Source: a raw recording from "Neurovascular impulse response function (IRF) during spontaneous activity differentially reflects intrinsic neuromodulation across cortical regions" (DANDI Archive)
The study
The authors use widefield imaging of dorsal cortex in awake, head-fixed mice to relate spontaneous neuronal activity, neuromodulator release (norepinephrine or acetylcholine) and haemoglobin changes, while tracking arousal. Single cells are not resolved.

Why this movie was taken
It is one of many resting-state recordings, not chosen for what it shows; no stimulus was given. Female Thy1-jRGECO1a mouse Thy1_152, windows over both hemispheres, anterior up (picture may be rotated or mirrored). Left: neuronal calcium (jRGECO1a). Middle: acetylcholine (GRAB-ACh). Right: total haemoglobin (blood volume from reflectance). All show the same field; brighter is more, relative to each pixel's clip median, so constant levels are invisible. Black is outside exposed cortex. Ranges: calcium -5.4 to +9.9% dF/F, GRAB -3.9 to +7.8% dF/F, haemoglobin -3.0 to +4.3 uM. The excerpt covers 0-54 s, 181 frames, 0.3 s apart; in the middle and right panels every second frame is interpolated. Smoothed; fluorescence corrected for haemoglobin absorption, though vessel artefacts can remain; motion and bleaching uncorrected. No spatial scale. Pupil diameter (recording median 54%) was 49-51% at 0-8 s, 55-65% at 8-24 s, then 46-56%; body movement was highest at 20-22 s.

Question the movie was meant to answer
How do calcium, acetylcholine and blood volume vary over the cortex at rest, and does their relationship depend on arousal?

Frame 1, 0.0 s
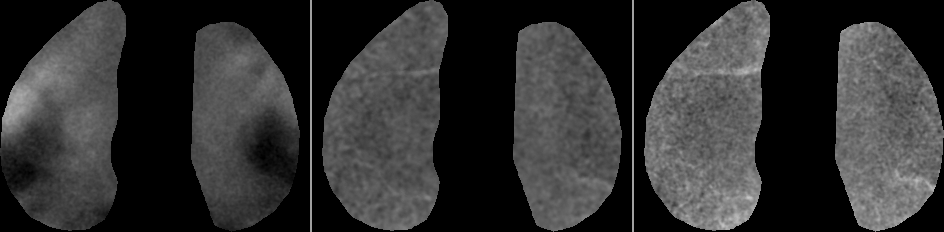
The dorsal cortex of an awake mouse is resting here, with three coupled systems on view. Neurons expressing jRGECO1a under Thy1, mostly excitatory pyramidal cells, report pooled spiking and dendritic calcium. GRAB-ACh reports acetylcholine, which in cortex comes mainly from basal forebrain axons and is known from other work to rise with pupil dilation and movement. Total haemoglobin reports blood volume: active neurons, glia and interneurons normally dilate arterioles about a second or more later, while neuromodulators can also alter vessel tone. The recording asks how these signals covary as arousal drifts.

At this moment the pupil is slightly below its recording median, suggesting modest arousal. Neuronal activity is nonetheless regionally organised: calcium is well below its median in matching posterolateral patches of both hemispheres, perhaps lateral sensory cortex, and higher just anterior to them, most strongly in one hemisphere. This near-mirror pattern suggests the hemispheres are coordinated, through callosal or shared thalamic input. Acetylcholine is nearly uniform and close to its median, and blood volume shows no matching dip, so neither follows the calcium map at this instant; a vascular lag could explain the latter. Thin vessel lines appear in the haemoglobin map and faintly in GRAB-ACh, where they are probably residual absorption or motion rather than transmitter.

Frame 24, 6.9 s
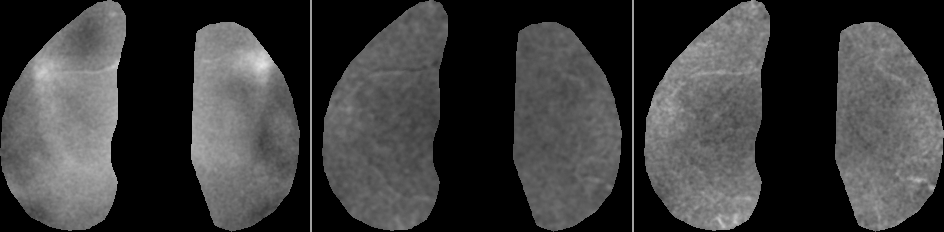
Cortical networks are switching regions on and off within about a second while the pupil stays at 49-51%, so these shifts need no change in arousal. Medial neurons of both hemispheres burst together at 0.6 s, about 4% above their median, and are quiet again by 1.2 s. The posterolateral calcium dip lifts by 1.2 s and is back by 1.8 s; activity then alternates between lateral and medial cortex. The strongest event is one-sided: at 4.2 s a lateral focus in one hemisphere climbs to the display ceiling while its counterpart is below its median. By 6.9 s calcium is broadly raised medially, with an anterolateral focus in each hemisphere. Rough mirror symmetry therefore usually holds, fitting shared callosal or thalamic drive, but not for every focus. Such alternation resembles the slow fluctuations of quiet wakefulness, but whether activity travels or switches in place is unclear.

Acetylcholine does not follow these patches: GRAB-ACh dips slightly around 3.6 s, is weakly raised (about 1%) from 4.8 to 6.0 s and falls back. Blood volume rises modestly by 4.8 s on both sides, most laterally, and eases by 6.6 s. Because both hemispheres share it, it is not a purely local response to the one-sided 4.2 s focus. The GRAB-ACh rise overlaps it in time and place, so haemoglobin may contribute; its vessel line reverses sign, which points to motion or imperfect correction.

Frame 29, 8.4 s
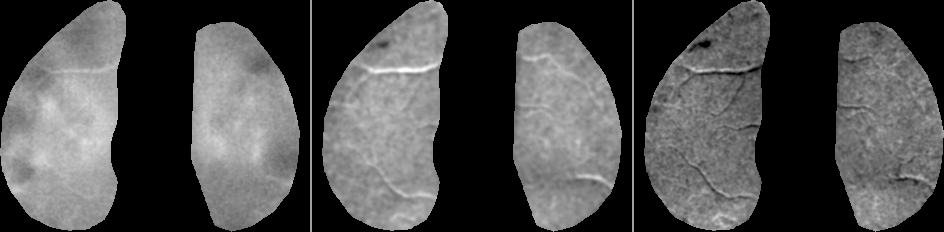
The cortex appears to be entering a more aroused state. GRAB-ACh rises about 2.5% across both hemispheres between 7.2 and 7.8 s and stays up at 8.4 s, close to when the pupil begins dilating beyond 55% and body movement and whisking increase. Such a broad, near-uniform rise fits basal forebrain axons releasing acetylcholine together; in other mice, cortical cholinergic axons track pupil and whisking through a partly global signal (PMC10238096). It is much larger than the weak rise at 4.8-6.0 s.

Neurons still act regionally: lateral calcium dips in both hemispheres at 7.2 s, then medial cortex jumps to about 5% above its median at 7.5 s and stays raised through 8.4 s with shifting foci, longer than the earlier brief bursts. The jump roughly coincides with the acetylcholine rise, so their order is unclear.

Blood volume is slightly raised at 7.8 s and returns to about its median by 8.4 s, slipping below it frontally, despite active neurons. Noradrenergic constriction on arousal is possible but unmeasured here. The GRAB-ACh rise starts before this fall, arguing against absorption alone. Paired bright and dark vessel edges suggest the brain shifted, so they cannot be read as vessel diameter changes.

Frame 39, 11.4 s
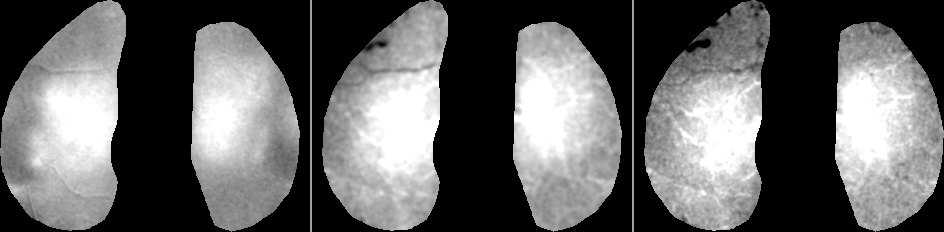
Medial cortex in both hemispheres has entered a strong, sustained active state, and its blood supply follows. After a brief lull at 9.0 s, medial calcium climbs from 9.3 s to more than 8% above its median and first reaches the display ceiling by 9.6 s. It then stays high through 11.4 s with only a shallow easing near 10.2-10.5 s. The pupil is now 55-65%, so arousal accompanies this surge.

Blood volume keeps falling to 9.6 s, most in frontal cortex. By 10.2 s branching vessels fill in both medial cortices and the tissue around them rises too, by about 2.5 uM; the branches intensify through 10.8 s. At 11.4 s the whole medial territory brightens, to about 4 uM. Vessels and tissue thus begin rising together, within 0.3-0.9 s of the surge at 9.3 s. That fits dilating pial arterioles and the bed they feed, although medial neurons had already been active since 7.5 s. Frontal cortex, where calcium rises about half as much, gains little blood.

GRAB-ACh stays 2-3% above its median through 9.6 s, so the rise at 8.4 s was the start of sustained release, and it surges further by 10.2 s and 11.4 s. It carries the medial vessel branches, so imperfect correction inflates it there. It is also raised in frontal cortex, where blood volume is near its median at 11.4 s, so much of it is probably real release.

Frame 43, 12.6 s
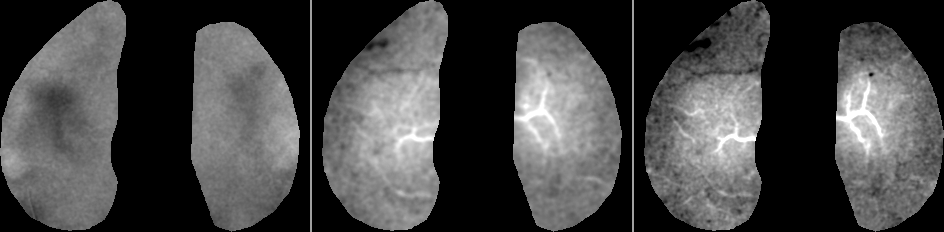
The medial cortical network shuts its burst down within about a second, although the pupil is still dilated at 55-65%, so sustained arousal does not mean sustained firing. Medial calcium is still high at 11.7 s, fades through 12.0-12.3 s and is near 1-2% by 12.6 s; a lateral focus in each hemisphere lingers to 12.3 s. By 12.6 s neurons just lateral to the former surge fall below their median in one hemisphere, while the matching patch opposite falls only to about its median, and the far lateral edges rise. Synaptic inhibition or lost recurrent drive could produce this undershoot.

Blood volume in the tissue falls from its peak between 11.4 and 12.0 s, to about 2 uM, and holds there at 12.6 s, while trunks joining at the midline stay bright. They may be still-dilated arterioles, perhaps anterior cerebral branches, or veins draining toward the sagittal sinus. With blood volume sampled only every 0.6 s, its fall cannot be ordered against the loss of calcium, and the extra brightness at 11.4 s rests on a single sample.

GRAB-ACh falls too yet keeps the same vessel tree, so haemoglobin contaminates it. It is still well above its median at 12.6 s, even in frontal cortex where blood volume is low, so acetylcholine release probably outlasts the burst.

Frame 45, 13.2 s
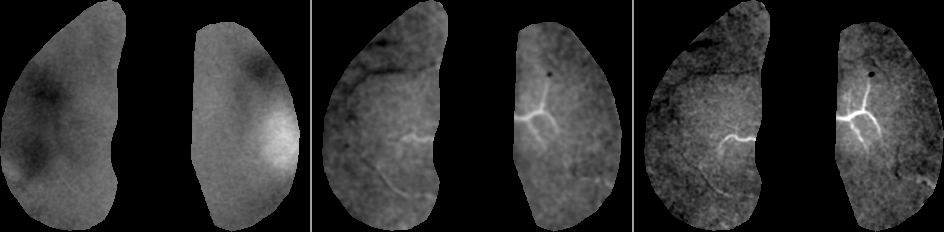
The two hemispheres now part ways laterally, the clearest break so far from the mirror symmetry. At 12.9 s neurons at both lateral edges are active, but by 13.2 s one side has grown into a strong, compact focus while its counterpart has dropped below its median. Shared drive therefore does not fix both sides. A one-sided sensory or thalamic input, or local inhibition ending the burst earlier on one side, could explain this. The more anterior dip stays roughly bilateral, so coordination is lost only regionally.

Blood volume keeps draining: tissue falls below its median frontally and laterally, and the medial trunks fade without vanishing, as expected if dilation is relaxing after the medial burst. The new lateral focus has no local blood response yet, consistent with vascular lag.

GRAB-ACh sinks across both hemispheres to near its median while the pupil stays at 55-65%. Release has probably subsided before pupil size, though falling haemoglobin may contribute.

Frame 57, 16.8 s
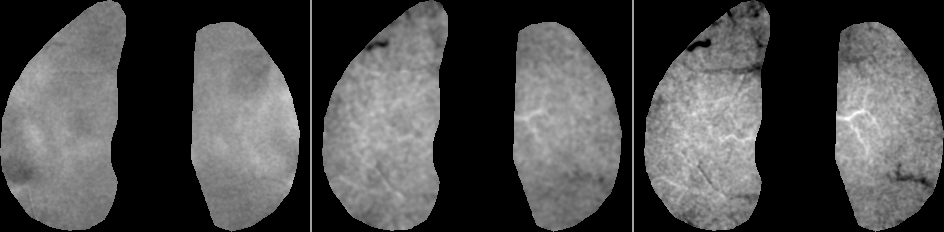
The two hemispheres take turns laterally and then rejoin in another medial burst. The one-sided lateral focus fades by 13.8 s and reappears on the same side at 15.0 s. Both lateral edges are active at 15.3 s, and at 15.6 s only those of the other hemisphere are, while medial cortex is quiet on both sides, so the asymmetry at 13.2 s was not a fixed bias. At 15.9 s medial neurons surge bilaterally, by about 6% within one 0.3 s step, perhaps through shared thalamic or callosal drive; by 16.8 s medial calcium has eased to 3-4%.

Acetylcholine fluctuates within one dilated-pupil period (55-65%): GRAB-ACh sinks lowest around 14.4 s, recovers, then rises broadly by 16.2-16.8 s. It falls to 14.4 s as haemoglobin recovers, and rises by 16.2 s as haemoglobin dips, so real release probably contributes despite vessel contamination.

Blood volume jumps by 16.8 s over medial and lateral cortex, but not frontally. Coming 0.6-0.9 s after the burst, this fits rapid dilation, though an arousal-linked contribution is possible. The medial vessel tree has faded but not vanished. The earlier lateral foci evoke no clear local response.

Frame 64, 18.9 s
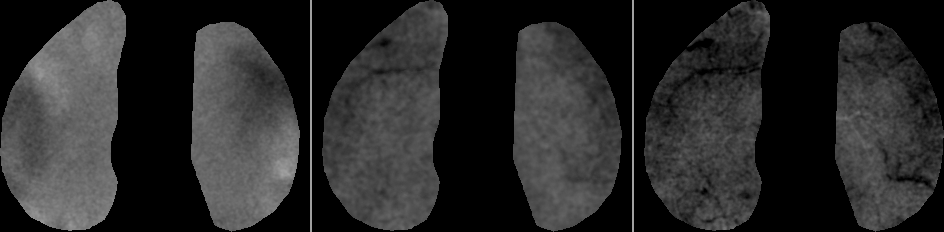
Cortical neurons complete another medial burst, then hand activity back to lateral areas as blood volume drops away. Calcium rises across medial cortex at 17.4-17.7 s, more strongly in one hemisphere at its lateral focus, while the far lateral edges stay lower. By 18.3 s the pattern reverses, with lateral foci in both hemispheres. By 18.9 s lateral dips return on both sides, leaving an anterolateral focus in one hemisphere and a posterolateral one in the other.

Acetylcholine peaks with the burst at 17.4 s, nearly 4% above its median, then falls to its median or slightly below by 18.9 s while the pupil remains at 55-65%. GRAB-ACh is as raised in frontal cortex, where blood volume is not, so real release probably contributes. The transverse vessel brightens in GRAB-ACh and faintly in calcium without doing so in haemoglobin, suggesting motion or imperfect correction.

Blood volume is still up at 17.4 s, about 1.5 s after the 15.9 s burst, then falls below its median by 18.0 s and further by 18.6 s, with no new rise for the 17.7 s peak. A change this quick could be relaxing vessels or vasoconstriction, but may include movement or pulsation.

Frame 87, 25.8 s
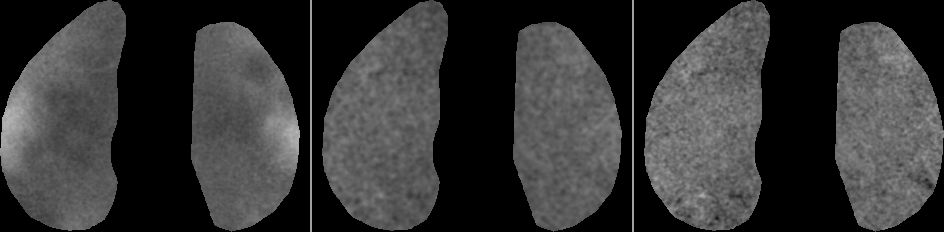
Cortex first falls into a pause, then medial neurons burst repeatedly, with lateral activity between. Calcium drops deeply at 19.5-19.8 s, most in one hemisphere. A modest medial burst follows at 20.1 s, around when body movement peaks (20-22 s). By 21.3 s medial cortex is quieting and both hemispheres have lateral foci, which give way by 22.2 s to deep lateral dips and a strong anterolateral focus in one hemisphere, matched on the other side by 22.5 s. Stronger bilateral medial bursts come at 23.7 s and 24.9-25.2 s, with lateral activity at 24.6 s and again on both sides at 25.8 s, as the pupil returns to about its median. This alternation therefore persists as arousal subsides.

Acetylcholine shows no clear movement-linked surge: GRAB-ACh is low at 19.2 s, stays near or below its median, and is slightly raised around the medial bursts at 24.0-25.2 s. Vessel lines switch from dark to bright, so brain motion or imperfect correction obscures small changes.

Blood volume recovers from its lowest point, at 19.2 s, to just above its median by 23.4 s, perhaps from the medial burst or relaxing constriction. Frontal blood volume rises at 23.4-24.0 s on both sides, more in the hemisphere whose anterolateral focus came first. Following matching foci by about a second, and exceeding the rise elsewhere, this is a plausible local neurovascular response.

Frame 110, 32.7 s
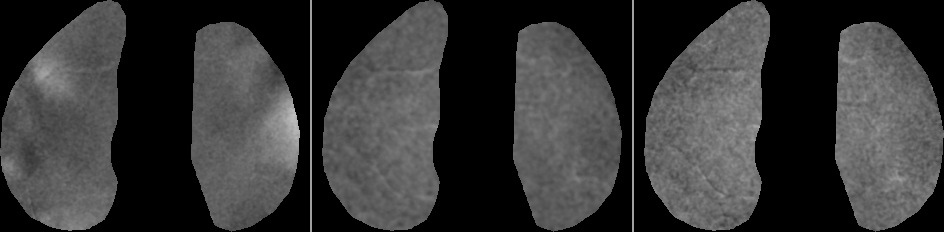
Medial cortex fires brief bilateral bursts between lateral foci and deep pauses, while the pupil sits near its recording median (53-56%), so these large swings need neither dilation nor marked constriction. Lateral calcium drops at 26.7 s, most deeply in one hemisphere, and the same side then shows a strong lateral focus at 27.3 s; both lateral edges are active at 28.2 s. Medial neurons burst at 28.8 s. At 29.4 s foci occupy anterolateral cortex on both sides. By 30.3-30.6 s the anterior focus in one hemisphere has become a deep trough, perhaps a synchronous pause in local firing. Larger medial bursts follow at 30.9-31.2 s and 32.1 s, about 5% above the median, before different anterolateral and lateral foci appear at 32.7 s.

GRAB-ACh falls across both hemispheres to a trough at 28.2 s, rises by 28.8 s with the first burst, dips at 30.6 s and rises again with the burst at 31.2 s. Haemoglobin is still slightly low at 28.8 and 31.2 s, so absorption does not explain these rises and real acetylcholine fluctuations are likely, though a little calcium-indicator light can leak into the GRAB channel in such microscopes (3-9%; PMC11177117).

Blood volume peaks broadly at 29.4 s and again at 31.8 s, each about 0.6 s after a medial burst. Delayed dilation is plausible, but the breadth and speed also allow shared vascular control or pulsation.

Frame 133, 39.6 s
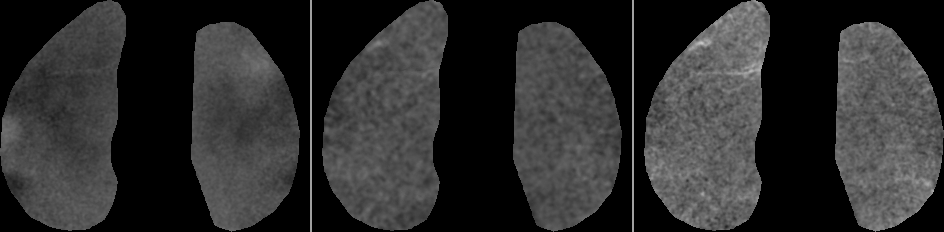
Cortical neurons alternate between coordinated pauses on both sides and short medial bursts, then quieten, with the pupil near its median (53-56%) and the body still. Anterior troughs open on both sides at 33.0 s, medial cortex bursts at 33.3-33.6 s, and lateral calcium is raised at 33.9 s. Deep anterolateral troughs return at 35.1 s, a medial burst follows at 35.4 s, and the lateral edges are active again at 36.0 s. A strong lateral-edge focus appears in one hemisphere at 36.9 s, and at 37.2 s a narrow active strip runs between troughs in each hemisphere, roughly mirrored. Its sharp edges suggest neighbouring areas in opposite states, perhaps synchronous pauses under shared thalamic or callosal drive. A weak medial burst at 37.8 s follows, and by 39.6 s only weak foci remain.

Acetylcholine rises with medial activity by 34.2 s, then declines broadly to a low at 37.2 s and recovers only partly, consistent with reduced basal forebrain release. GRAB-ACh changes little as haemoglobin swings up at 36.0 s and down to 37.2 s, so blood volume alone does not explain it.

Blood volume drops at 35.4 s, during the medial burst, and is raised 0.6 s later; it also rises at 34.2 and 38.4 s, about 0.6 s after the other bursts. Repeated timing favours a link to the neurons, but changes this fast and widespread may include motion or breathing effects. Frontal vessels stay bright through 39.6 s, possibly dilated after frontal activity.

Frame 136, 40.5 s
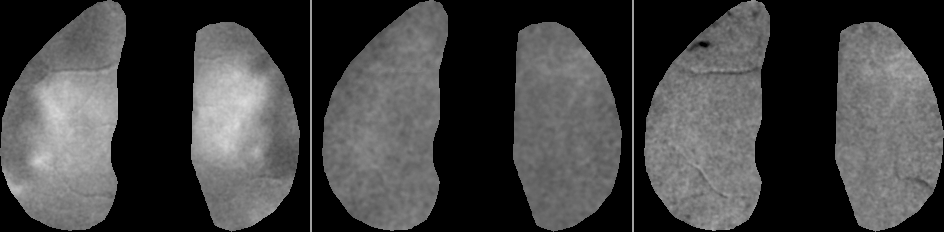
Medial neurons in both hemispheres switch from quiet to a broad burst in at most 0.3 s. Calcium jumps by about 5% at 39.9 s, strongest in a lateral focus on one side and an anterior one on the other. It eases medially at 40.2 s, then rises again by 40.5 s into roughly mirrored territories, while frontal cortex and most of the lateral margins stay lower. A near-simultaneous bilateral onset suggests shared thalamic or callosal drive, perhaps a rebound from the preceding pause. It needs no marked dilation, because the pupil stays near its median (53-55%), but body movement and whisking increase from about 40 s after a long still period, so a small movement may accompany the burst. A small posterolateral patch in one hemisphere flips from trough to focus, so the lateral margin is not uniformly quiet.

GRAB-ACh climbs modestly and broadly, from just below to just above its median, so some acetylcholine release probably accompanies the burst; interpolation leaves their order unclear.

Blood volume does not rise with the neurons, as expected this early. Paired vessel edges at 40.2 s indicate a brain shift, fitting that movement, so the brief haemoglobin dip cannot be read as constriction.

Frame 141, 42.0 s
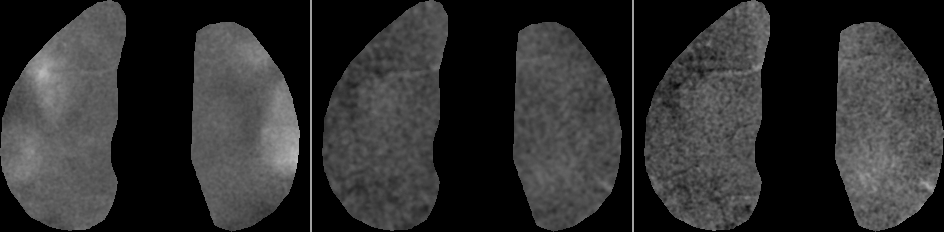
Medial neurons let their burst fade within about 0.6 s, fire again, then yield to lateral cortex. Calcium fades by 40.8-41.1 s, when one hemisphere has an anterolateral trough beside an active lateral edge. Medial cortex rebounds on both sides at 41.4 s to about 4% above its median, nearly as strongly as at 40.5 s, then gives way to bilateral lateral activity at 41.7-42.0 s. These lateral foci are matched only loosely: one hemisphere has a broad lateral band, the other a sharper anterolateral focus. Local inhibition or competing thalamocortical inputs could drive the alternation. The pupil remains near its median while body movement is briefly raised.

GRAB-ACh rises by 40.8 s, is highest at 41.4 s with the second burst and drops below its median by 42.0 s. It outlasts the haemoglobin rise, so a brief acetylcholine release is plausible, but its bright vessels, dark in haemoglobin at 41.4 s, show correction errors.

Blood volume jumps broadly by 40.8 s, even frontally where calcium is lower, and falls by 41.4 s. It comes about 0.9 s after the 39.9 s onset, as a response could, but it is too brief and widespread to attribute simply to burst-driven dilation; movement or physiological pulsation may contribute. The slight posterior recovery in one hemisphere at 42.0 s could be a local response.

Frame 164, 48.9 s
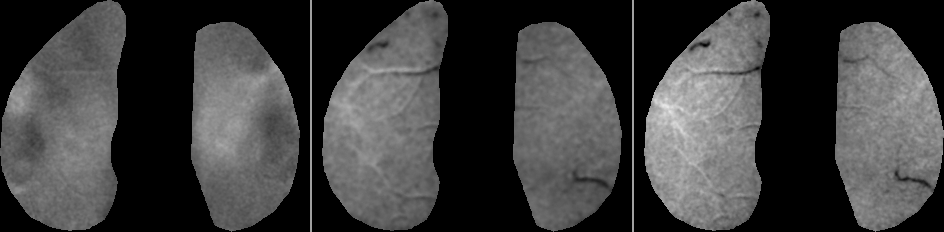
Neurons pass through two very broad pauses, each followed by a medial burst. Medial cortex fires briefly at 42.9 s; at 43.2 s one hemisphere is active along its lateral edge while the other has a lateral trough. By 44.4 s deep, roughly mirrored troughs cross both hemispheres, the widest pause so far, with about two thirds of the cortex more than 2% below its median; lateral-edge and anterolateral foci are spared. Medial calcium bursts bilaterally at 45.3 s, perhaps a rebound from shared inhibition or withdrawn thalamocortical drive. A one-sided lateral focus at 46.5 s precedes a second wide pause at 46.8-47.1 s, then a focus appears in the opposite hemisphere at 47.4-47.7 s and medial cortex rises again from 48.3 s. The pupil is now slightly below its median (about 50-54%) and the body is still, fitting modest arousal.

GRAB-ACh is low through both pauses and rises with the medial activity at 45.6-46.2 s and 48.6 s. Acetylcholine may help set these states, but haemoglobin moves similarly and GRAB-ACh carries its vessel tree, so the size of release is uncertain.

Blood volume rises anterolaterally on both sides at 45.6 s, a plausible delayed response to the foci there. At 48.6-48.9 s branches fanning from one lateral margin brighten, about a second after that hemisphere's lateral focus and more than on the opposite side. They are perhaps dilating middle cerebral artery branches, though dark vessels elsewhere suggest motion contributes.

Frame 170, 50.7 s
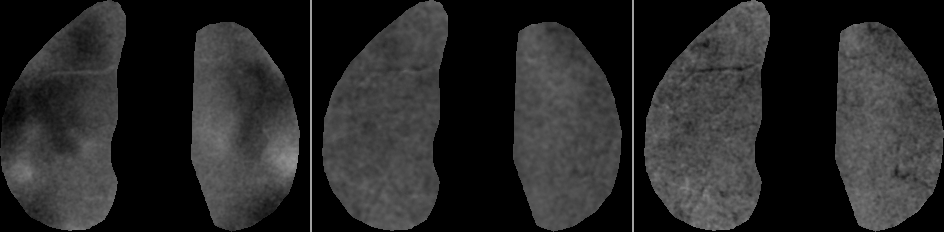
Cortical neurons pass from a brief bilateral burst into another pause within about 1.2 s. Calcium rises across medial cortex in both hemispheres at 49.5 s, then activity moves to both lateral edges by 50.1 s as medial cortex dims. At 50.4 s the anterolateral edge of one hemisphere flips from active to deeply quiet, and by 50.7 s roughly mirrored troughs cross both hemispheres, sparing a posterolateral focus on each side. This resembles the 44.4 s pattern but covers only about half as much cortex, perhaps through a weaker shared withdrawal of thalamocortical drive, with the pupil at about 50%.

GRAB-ACh is highest at 49.8 s, just after the burst, then falls broadly below its median as the pause deepens. Haemoglobin has already dropped by 49.8 s, so acetylcholine probably does fluctuate here, although bright vessels in GRAB-ACh reveal correction errors.

The fan of vessels is still bright at 49.2 s, when blood volume is raised about twice as much there as at the opposite lateral edge, and fades by 49.8 s as the whole map falls. The shared fall suggests a common vascular change, but the one-sided excess, with the body still, keeps local arterial dilation plausible.

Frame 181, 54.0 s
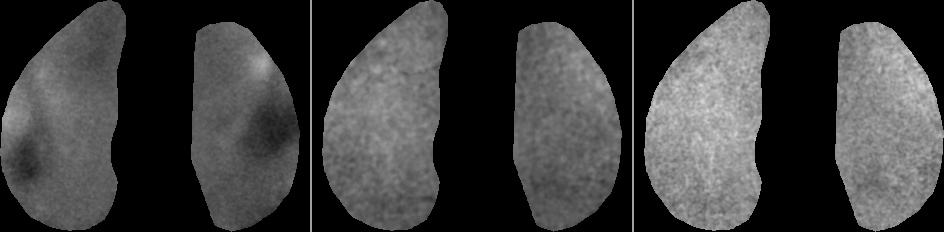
Cortical neurons go through a run of wide pauses, the last of them the widest in the clip, and a bilateral medial burst follows at once. One hemisphere's lateral edge is strongly active at 51.3 s but almost wholly silenced by 51.9 s, when nearly two thirds of the cortex is more than 2% below its median. By 52.2 s the pause has narrowed to matching posterolateral troughs in both hemispheres, which ease by 52.5-52.8 s. At 53.1 s about 70% of the cortex is again low, and 0.3 s later medial neurons surge on both sides, perhaps a rebound through shared thalamocortical drive. By 54.0 s the burst is over and shallower posterolateral troughs have returned, so similar territories pause repeatedly. The pupil is small at 46-51%, and body movement increases again in the last 2 s.

GRAB-ACh reaches its lowest level of the clip at 51.6 s, about 3% below its median, and rises from 53.4 to 54.0 s. It starts rising with the burst while haemoglobin dips, so acetylcholine release probably contributes, although dark vessels at 51.3-52.2 s show correction errors.

Blood volume is modestly raised laterally at 52.2 s, a plausible delayed response to the earlier lateral foci, and frontally at 52.8 s. The broad rise at 54.0 s is clearly larger, about 1.2 uM, and comes 0.6 s after the medial burst, so a vascular response is plausible, though movement or shared vascular control remains possible.

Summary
Cortical pyramidal neurons, basal forebrain acetylcholine axons and cortical vessels interact here without a stimulus. Calcium switches within about a second between bilateral medial bursts and lateral foci or pauses, often roughly mirrored across hemispheres, which suggests shared callosal or thalamic drive, though lateral foci can be one-sided (4.2, 13.2 s). Early on, a medial burst (0.6 s) and posterolateral troughs come and go at constant pupil size. As the pupil dilates (8-24 s), acetylcholine rises broadly from 7.5-7.8 s and stays raised to 12.6 s, medial neurons stay active for about 5 s (7.5-12.3 s), and a medial vessel tree fills by 10.2 s, still bright at 12.6 s after neurons have quietened. A second medial episode lasts from 15.9 to 18.0 s. After that, with the pupil near and later below its median, medial bursts last a second or less (24.9, 28.8, 31.2, 32.1, 40.5, 41.4, 45.3, 49.5, 53.4 s) and alternate with wide pauses (44.4, 46.8, 51.9, 53.1 s). Acetylcholine falls in the later pauses and rises with most medial bursts.

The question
The movie answers this partly. Calcium varies fastest and most regionally. GRAB-ACh is broad and follows medial calcium closely (correlation about 0.8 with no lag, not explained by haemoglobin), during dilation and after it. Two other acetylcholine recordings, one from the same mouse, show the same link, and a norepinephrine recording shows it only weakly. Some leakage of calcium-indicator light is expected (3-9%; PMC11177117), too little to explain most of it. Blood volume is broad and tends to rise about 0.6 s after medial calcium (correlation about 0.7), also in the other recordings. The response is large for the 7.5-12.3 s episode and small or absent for single short bursts. Lateral foci rarely evoke a clear local response (possibly at 23.4-24.0 and 48.6-49.2 s). The form of coupling is therefore similar at both pupil sizes; what differs is the size and duration of the events. Whether arousal itself changes coupling remains unresolved with one main dilation, 0.6 s sampling, vessel contamination of GRAB-ACh and motion.

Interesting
1. Similar posterolateral territories pause together in both hemispheres at 0.0, 1.8, 44.4, 46.8, 51.9-52.2 and 53.1 s. They may be sensory areas, perhaps whisker cortex, entering synchronous down states. The recurrence is clear; area and mechanism are guesses. Test with sensory mapping, local electrode recordings and whisker video.

2. Medial bursts, as at 40.5 s, stop at fairly sharp borders, leaving frontal cortex and most lateral margins lower, and several start within 0.3 s of a pause (15.9, 39.9, 53.4 s). This could mark a network with common thalamic or callosal input that rebounds together. I am fairly confident of the pattern, not the cause. Test by atlas registration and by silencing thalamus or one hemisphere.

3. The medial vessel tree fills strongly only from 10.2 s, during pupil dilation, takes until about 18 s to fade, and does not reappear around the 40.5 s burst. The simplest reason is that the earlier activity lasted about 5 s and was nearly twice as large. Brain state may also gate dilation, perhaps through noradrenergic tone. Confidence in gating is low with one episode and motion present. Test with many bursts matched for size and duration, two-photon arteriole diameters and noradrenergic manipulation.

